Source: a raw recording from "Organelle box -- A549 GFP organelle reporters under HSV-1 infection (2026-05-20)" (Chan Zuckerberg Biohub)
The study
Live A549 human lung adenocarcinoma cells, each well carrying one GFP-tagged organelle marker, were left uninfected or infected with mCherry-tagged herpes simplex virus 1 at MOI 3 and filmed by spinning-disk confocal. With this marker there are 9 uninfected fields (D5) and 16 infected fields (C5); fields of one well may overlap and are not independent replicates.

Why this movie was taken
It is one of a collection surveying organelles with and without infection, and was not chosen for what it shows. It serves as a no-virus comparison. Top left: GFP-RAB11A (recycling endosomes), a maximum projection that may not span the cells' whole depth. Top right: label-free phase. Bottom left: viral mCherry channel, which reports infected cells. Bottom right: Hoechst (DNA). The last three are single planes. Eight frames at 0, 3, 6, 9, 12, 15, 18 and 21 h after virus was added to the infected wells; 0.349 µm per pixel. Fluorescence has fixed contrast, gamma 0.7, and may saturate; bleaching, drift and focus are uncorrected. Cells can move, divide or detach unseen between frames.

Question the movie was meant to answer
Without virus, do RAB11A signal, cell layer and nuclei change over 21 h, and what does the mCherry channel show?

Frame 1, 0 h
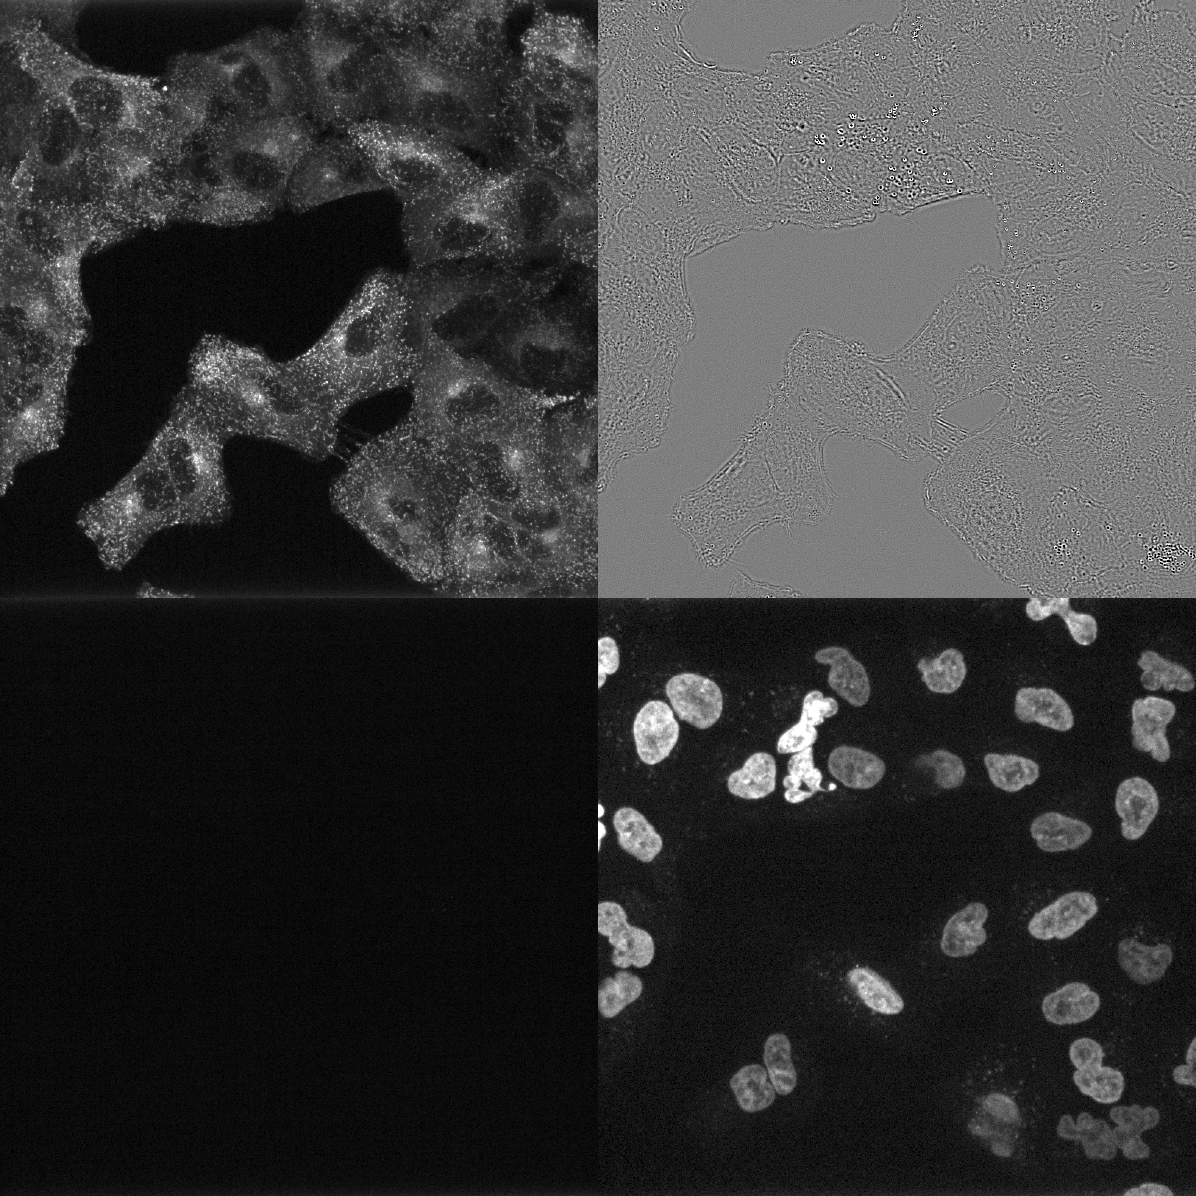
These A549 cells form an epithelial-like sheet in which RAB11A, a small GTPase, helps return endocytosed membrane and receptors to the surface. In other cells, RAB11A-positive recycling endosomes gather near the centrosome and send carriers outward along microtubules and actin, where motors such as myosin V help deliver them. GFP-RAB11A fits that layout here: fine puncta fill the cytoplasm to the cell margins, brighter clusters sit beside many nuclei, and the nuclei are excluded. Expression differs from cell to cell, probably reflecting uneven transgene levels.

The layer is subconfluent. Cells are flat and spread around a large cell-free gap, crossed partly by a chain of connected cells, and thin fibres still link neighbours across a smaller opening, so there is free edge for cells to migrate or grow into.

Most nuclei are intact, with textured interphase chromatin, but several are strongly lobed, and a few are lobed and very Hoechst-bright. These could be dying, or misshapen after faulty division; one frame cannot decide. Because no virus was added, such nuclei belong to the culture's baseline. The mCherry channel is dark, as expected without virus. The series now tests how far endosomes, layer and nuclei change through culture and imaging alone.

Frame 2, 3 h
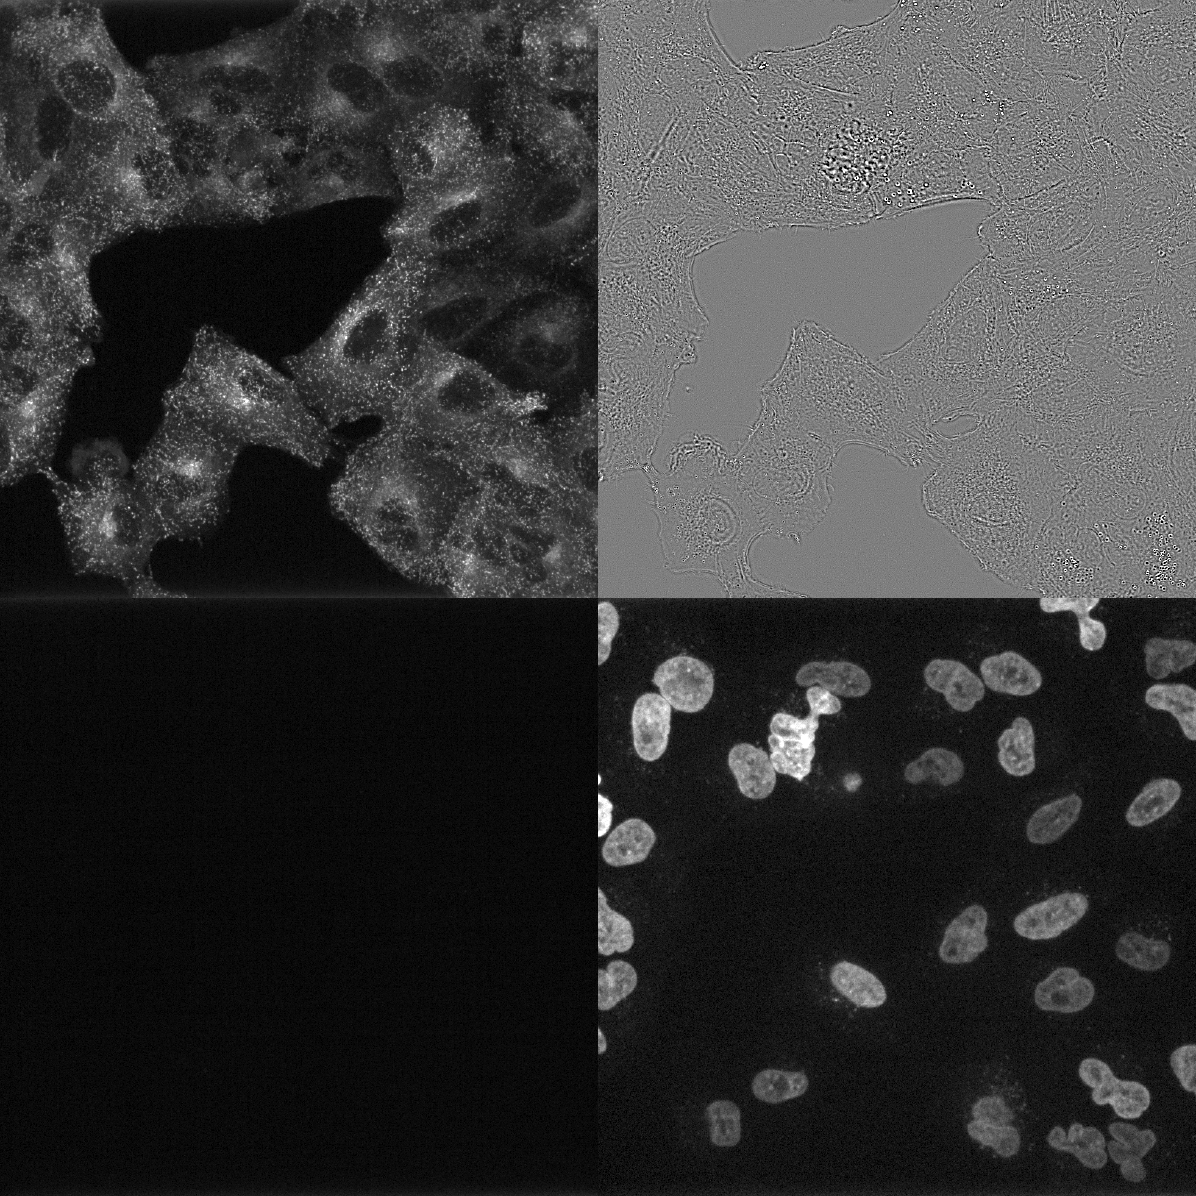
The uninfected sheet is remodelling by migration while its recycling system keeps its layout. The chain crossing the gap has lengthened: two neighbouring nuclei at its free end have moved apart, and the leading cell now extends a ruffled, lamellipodium-like margin and touches the sheet opposite. Actin-driven protrusion probably powers this. On the other side, cells have spread into the smaller opening, reducing it to a slit. RAB11A stays punctate, with a bright juxtanuclear cluster in each of the two separated cells, so the endosomes travelled with their cells.

The very Hoechst-bright lobed nuclei have shifted together but have not broken up, and the lobed nuclei at the sheet's far side also persist. That favours long-lived misshapen nuclei over rapid apoptosis, without excluding slow death. Beside the bright pair, one cell has probably rounded up for mitosis. Its nucleus has left the plane except for a small Hoechst body, its bright RAB11A focus has dispersed around a faint disc, and in phase a coarsely granular dome 20 to 25 µm across stands where the cell was flat. Condensed chromosomes lifted above the single Hoechst plane would fit, although early death would also thicken a cell. mCherry remains dark.

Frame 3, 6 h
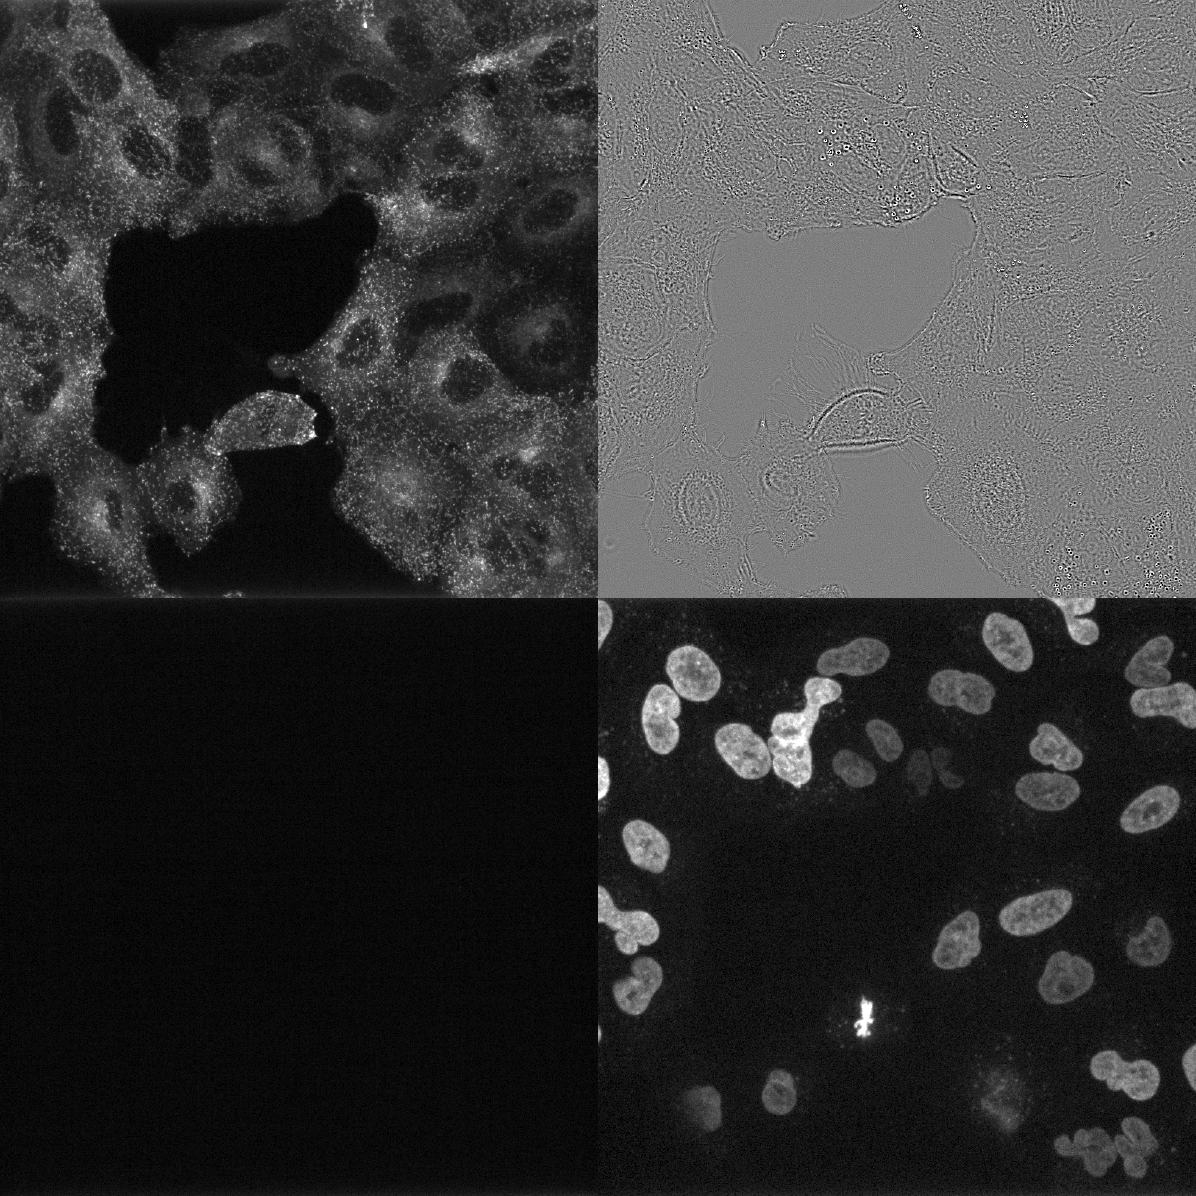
A cell of the bridge has entered mitosis and is probably near metaphase. Its oval interphase nucleus is replaced by a narrow, very Hoechst-bright plate with ragged edges, and the cell has contracted into a thick lens, leaving fans of retraction fibres across its former footprint. Adhesion loss and rising cortical tension probably drive this rounding, and it leaves mostly thin fibres joining the cell to the sheet. The plate lies across the cell's long axis, so a division along the bridge seems likely. GFP-RAB11A has lost its juxtanuclear cluster and appears throughout the cell and at its ends; its brightness partly reflects greater thickness in projection.

The cell that stood as a granular dome has flattened again. Two small, smooth nuclei replace its single nucleus and flank one shared RAB11A focus inside what looks like one continuous cell outline, so chromosomes probably segregated but cytokinesis either failed or left a boundary that RAB11A does not reveal. This recovery makes early death unlikely. Two fainter bodies in the neighbouring cell remain ambiguous. The bright lobed nuclei persist intact, and mCherry stays dark, so these events need no virus.

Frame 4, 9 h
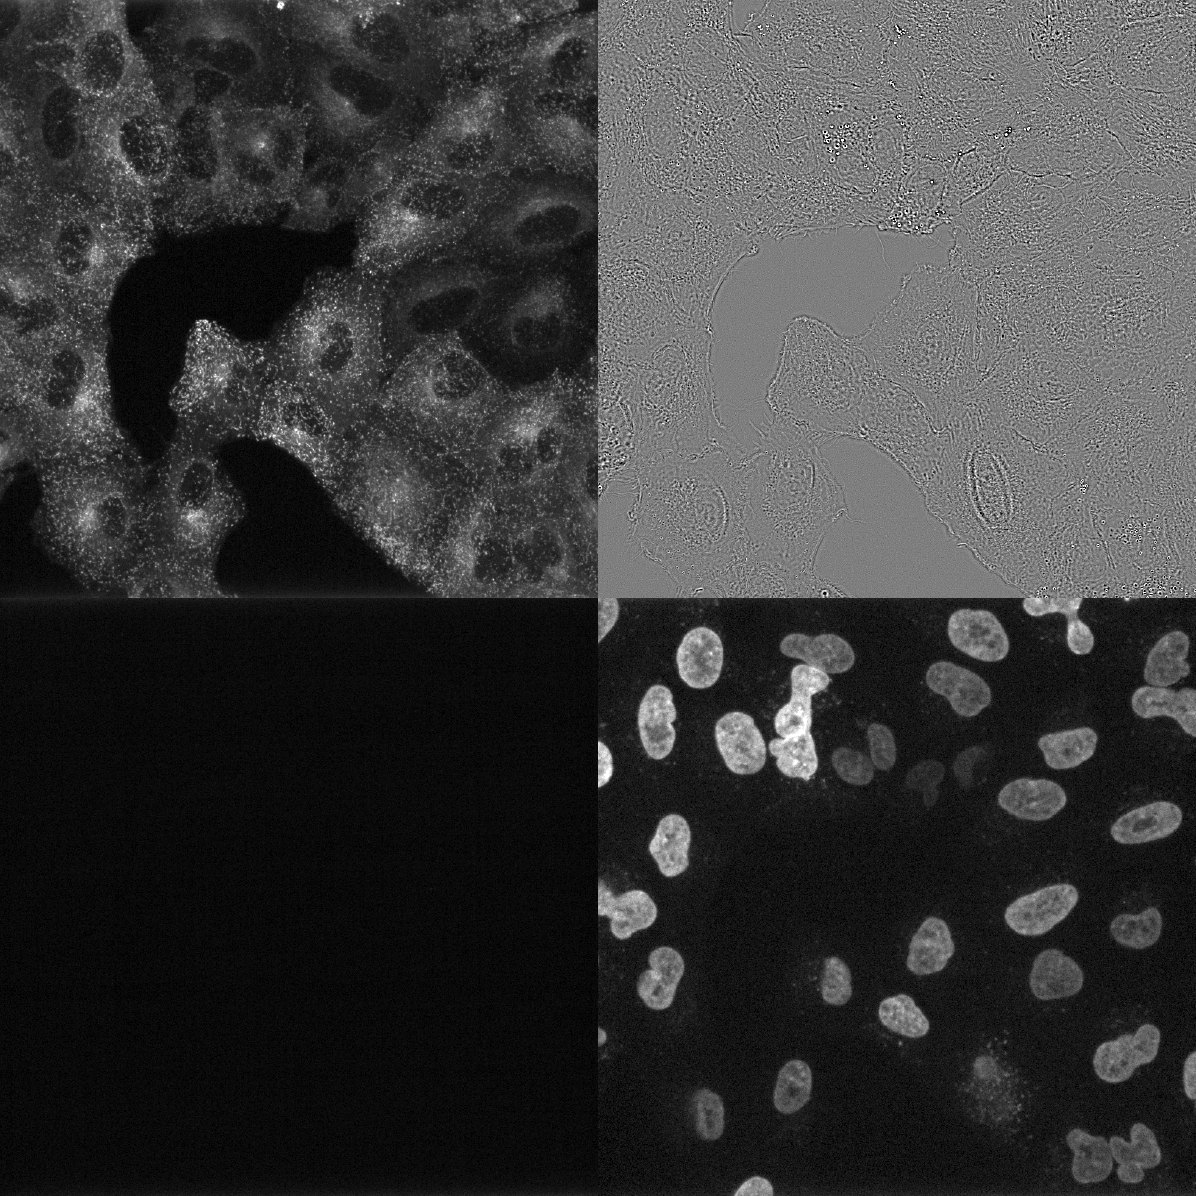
The mitotic bridge cell has divided and its daughters have re-entered interphase, all within 3 h; anaphase and cytokinesis fell between frames. Two small nuclei with decondensed, textured chromatin replace the plate, about 27 µm apart and separated roughly along the mother's long axis as predicted. Both daughters have flattened, and one has spread a broad margin over the area where the retraction fibres lay. In other cultured cells, these fibres keep a memory of the interphase footprint and guide respreading [PMC7614879]. The bridge is now a wide sheet joined to the layer. GFP-RAB11A is punctate again, inherited by both daughters and concentrated beside or around their nuclei, as expected when microtubules reorganise around the centrosome.

Migration has also nearly closed the small opening at the upper edge of the layer. A nearby cell shows a lens-shaped profile over scattered Hoechst dots and one small body; its nucleus may lie outside the plane, or it may be abnormal.

The smooth pair, by contrast, still lies close together and shares one bright RAB11A focus inside one outline, so that cell is probably binucleate. The bright lobed nuclei persist, and mCherry stays dark.

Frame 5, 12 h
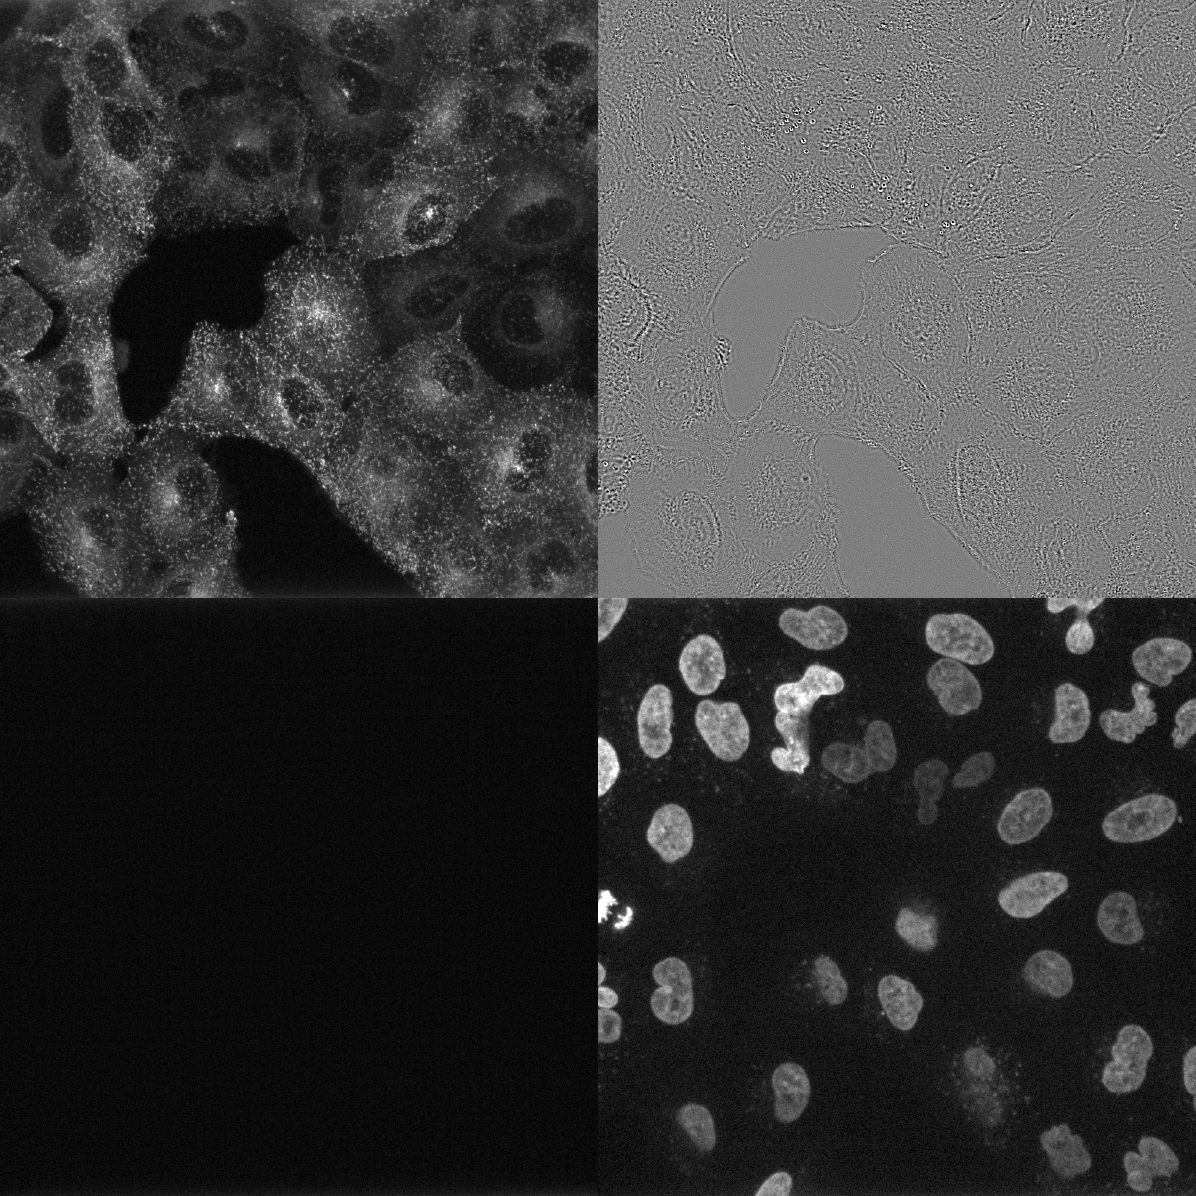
A second visibly condensed cell, at the outer edge of the sheet opposite the bridge, has probably entered mitosis. The lobed interphase nucleus there at 9 h has given way to intensely Hoechst-bright, ragged chromatin clumps, and the cell has contracted, opening a dark cleft against its neighbour. Its RAB11A is now diffuse, with no obvious juxtanuclear cluster. The ragged edges suggest condensed chromosomes more than apoptotic globules, but the field cuts the cell off, so I cannot tell its stage or whether chromosomes are misaligned. If it is the same cell, a misshapen nucleus does not bar mitotic entry.

In another cell, beyond the gap's far arm, RAB11A has drawn into a compact, bright focus over a large oval nucleus whose chromatin still looks interphase. Endosomes may be gathering tightly at the centrosome.

The bridge's larger cell has pushed a broad, rounded margin into the main gap, closing its far arm, probably by lamellipodial spreading. Both earlier daughters keep juxtanuclear RAB11A.

The two faint bodies now look like intact, dim nuclei. The smooth pair now touches and still shares one RAB11A focus, as expected of a binucleate cell. The bright lobed nuclei have changed shape without fragmenting. mCherry stays dark.

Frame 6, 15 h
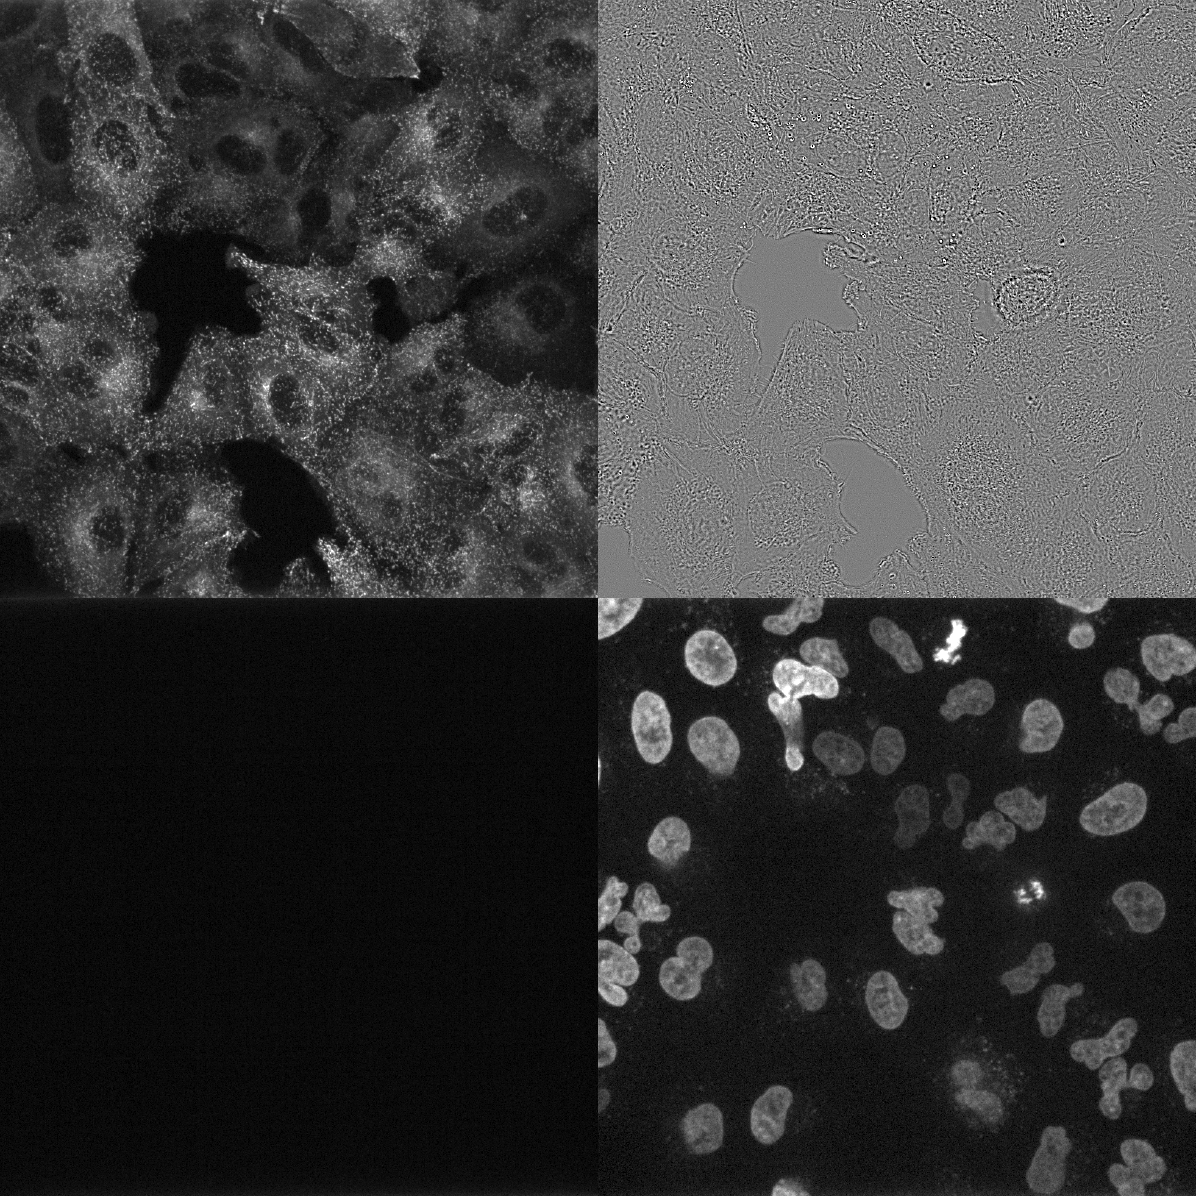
The uninfected layer is dividing actively, but many of its divisions probably fail to rebuild normal nuclei. The mitotic cell at the sheet's edge has re-spread and closed its cleft. Its condensed clumps have given way to a group of lobed, decondensed nuclei with small bodies between them, suggesting missegregation or slippage out of mitosis and supporting faulty division as a source of the misshapen nuclei. The oval nucleus that lay under a compact RAB11A focus is replaced by two irregular nuclei, with RAB11A now in two masses on opposite sides of them, so that cell probably divided unseen. Other single nuclei have likewise become pairs or a heavily lobed mass, although tracking across 3 h is uncertain. Repeated Hoechst excitation could contribute, but this field cannot test that.

Near the upper edge, another cell has contracted around a ragged, metaphase-like plate. A rounded cell farther in, freshly detached from neighbours so that small openings flank it, holds bright chromatin clumps, either a section through mitotic chromosomes or early death.

The lower very bright nucleus is drawn out into a blurred taper ending in a small knob. Migration keeps shrinking both large gaps, and interphase cells keep punctate RAB11A. mCherry stays dark.

